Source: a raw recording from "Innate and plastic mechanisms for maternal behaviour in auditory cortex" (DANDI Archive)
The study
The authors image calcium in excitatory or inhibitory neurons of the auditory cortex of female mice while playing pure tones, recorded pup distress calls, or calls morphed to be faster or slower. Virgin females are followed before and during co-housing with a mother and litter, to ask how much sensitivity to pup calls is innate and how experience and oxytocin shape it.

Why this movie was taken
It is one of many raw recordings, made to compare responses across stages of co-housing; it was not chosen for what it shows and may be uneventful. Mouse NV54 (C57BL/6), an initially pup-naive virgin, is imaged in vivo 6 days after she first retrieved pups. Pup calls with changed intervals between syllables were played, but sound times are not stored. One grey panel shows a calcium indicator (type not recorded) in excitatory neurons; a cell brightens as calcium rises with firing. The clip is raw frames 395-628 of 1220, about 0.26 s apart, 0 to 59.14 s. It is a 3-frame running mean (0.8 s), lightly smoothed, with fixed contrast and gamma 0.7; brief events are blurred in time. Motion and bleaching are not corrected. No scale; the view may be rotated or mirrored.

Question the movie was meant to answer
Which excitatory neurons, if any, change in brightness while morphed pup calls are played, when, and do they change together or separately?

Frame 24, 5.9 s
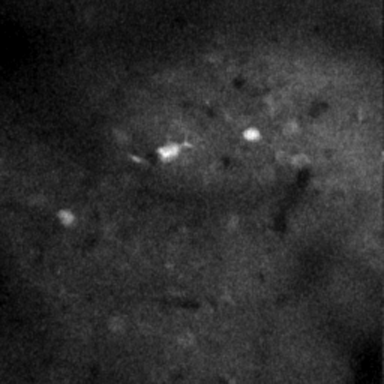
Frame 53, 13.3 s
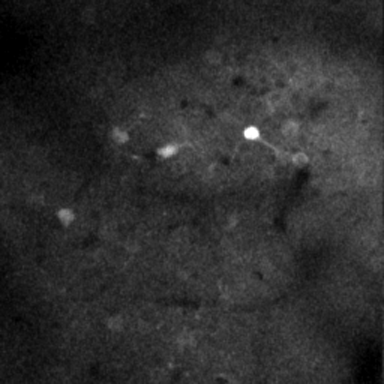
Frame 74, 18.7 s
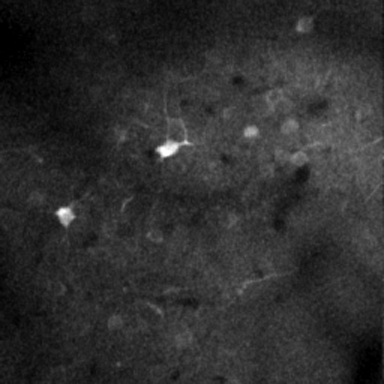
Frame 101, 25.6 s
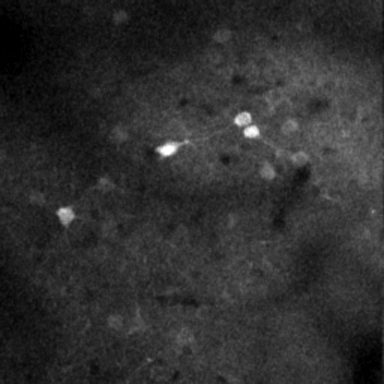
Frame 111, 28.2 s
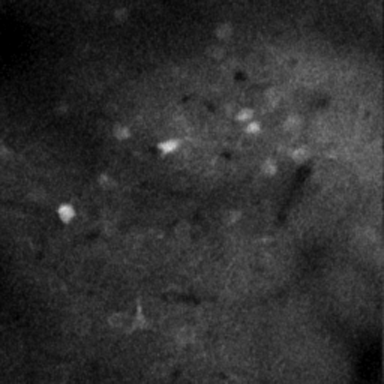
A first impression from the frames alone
The same constellation of fine neurites lights up twice, about 50 s apart, both times with the second and third neurons active. Seen: at 6.7-8.4 s a small bright punctum, an oblique thin neurite and a finer branch near the lower gap are lit. At 58-59 s a punctum and oblique neurite reappear at what look like the same places, with a branch again near the gap. In both periods the second neuron is bright, the soma across the gap (probably the third neuron) is raised, and the short segment beside the gap has recently been lit. The notes treat these neurites as separate passing events. Inference: they may be branches of one out-of-plane neuron, or a recurring ensemble, perhaps driven by a repeat of the same morphed call. The rest of the field differs between the two times, so this is not a global state. A matching focal depth could also expose the same neurites twice.

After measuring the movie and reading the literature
Three nerve-fibre fragments light up together, repeatedly
Three separate scraps of thin nerve fibre in a mouse's auditory cortex lit up together in 6 of at least 9 flashes across three recordings of the same mouse, so they are probably, though not provably, parts of one neuron whose cell body was not found, rather than a circuit tied to their bright neighbours.

What could not be tested comes first. No z-stack, soma or joining fibre identifies a parent cell, sound times are not stored, and the source paper could not be opened. 'One neuron' is therefore an inference.

The recurrence itself is clear. A bright dot, a slanting fibre and a short branch beside the lower dark gap light at 6.4-8.4 s and again at 58.4-59.1 s, at the same pixels, in 2 of 2 events; the maps agree only at zero offset. Regions drawn on the first event reach 13-18 noise SD in the second and at most 1.9 elsewhere. Of six fragments newly lit in the first event, just these three light afresh in the second; four others light only then. Frames with equally good landmarks lack them, so focus is unlikely. The running mean limits timing to about 0.8 s, and the clip ends during the second event.

The link to the neighbours is weak. The second neuron is as bright in 69% of frames and uncorrelated with the fibres. The third is raised both times but also alone (p=0.05). The segment by the small gap fires with them once, then about 2 s early.

The same mouse shows the trio in 2 of 2 other recordings; one other mouse does not. At 24 hours after first retrieval, with regions fixed on one epoch, all three pieces pass 3 SD in 3 of 5 epochs, and held-out correlations are 0.72-0.91 against shift maxima of 0.17-0.35. In the pup-naive recording they light together once, during pure tones. The total is 6 complete epochs of at least 9.

Several results go against a simple reading. The slanting piece misses two 24-hour epochs. Its position and the branch's differ by 10-13 px there, perhaps from another focal plane. The baseline match needs a fitted offset; at the whole-field offset only the dot passes, and the slanting region also brightens once without the dot. The segment shows that a single shared event can yield r=0.8.

I put one arbor at about 80%, two or three coupled cells at about 12%. The nearest work read is PMC6974354, where branches of one cell in a plane correlate at 0.92; global events and tracking of dendrites over days are also known. What remains is one further instance in one mouse. Firing during tones argues against exclusivity to pup calls. Whether a call repeat drove the two events, and whether experience changed the rate, are untested.

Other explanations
1) Two or three cells sharing input: about 12%. For: incomplete joint epochs (3 of 5 at 24 h), and timing too coarse to separate coupled cells. Against: same trio in 3 of 3 same-mouse movies, held-out r 0.72-0.91.
2) Recurring ensemble with N2, N3 and segment: about 4%. For: both cells raised in 2 of 2 events, N3 p=0.05. Against: N2 uncorrelated, N3 active alone, segment out of step in event 2; at 24 h r=-0.08, 0.07 and 0.14 (segment p=0.05), with uncertain cell identity there.
3) Focus exposing static fibres: about 3%. Against: equally matched frames lack them. For: the landmark measure is insensitive to small depth shifts, and the oblique trace dips when the field moves at frames 35-37.
4) Display, duplicate-frame or registration artefact: under 1%; the rest of the field differs.
5) A repeat of the same morphed call: compatible with 'one neuron', untestable without sound times. The trio's lighting during pure tones (1 epoch) argues that it is not exclusive to pup calls.

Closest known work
Nearest: PMC6974354 (passages read): in single-plane imaging of awake mouse V1, branches of one layer 5 neuron correlate at r=0.92 and under 3% of events are branch-specific. Same: separate fragments in one plane firing together. Differs: sparse labelling, morphology known from z-stacks. What is left as new: only an instance in auditory cortex, found again in three raw recordings of one mouse.
PMC6821494 (passages read): most dendritic transients coincide with global events; soma or trunk imaged, motor cortex.
PMC10192216 (passages read): dendritic ROIs tracked over days, and highly correlated ROIs treated as possible parts of one process; V1 layer 1.
PMC6968873 (passages read): stable core of correlated cells over weeks in mouse auditory cortex; cells, not neurites.
PMC8387235 (keyword passages): cites the source study; nothing on neurites in the passages returned.

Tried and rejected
My first count of six 24 h epochs came from a template threshold; fixed ROIs and thresholds give five, three of them complete, and the 81-83 epoch fails. A sparse masked template matched bright cells elsewhere and was replaced. The first N3 ROI was misplaced, re-centred in a check. Co-activity search for a soma gave only a weak ring near (240,228), lit at other times, not accepted. Focus change rejected.
Processing: the 3-frame running mean blurs onsets over 0.8 s and inflates correlations; circular shifts keep that smoothing, so it does not explain the agreement, but 'same frame' onset means no better than about 0.8 s. The 0.6 px smoothing and fixed contrast cannot create matching shapes 50 s apart. Saturation limits N2. The clip is 232 of 1220 frames and cuts event 2 off while rising, so recurrence in the remaining recording is untested.

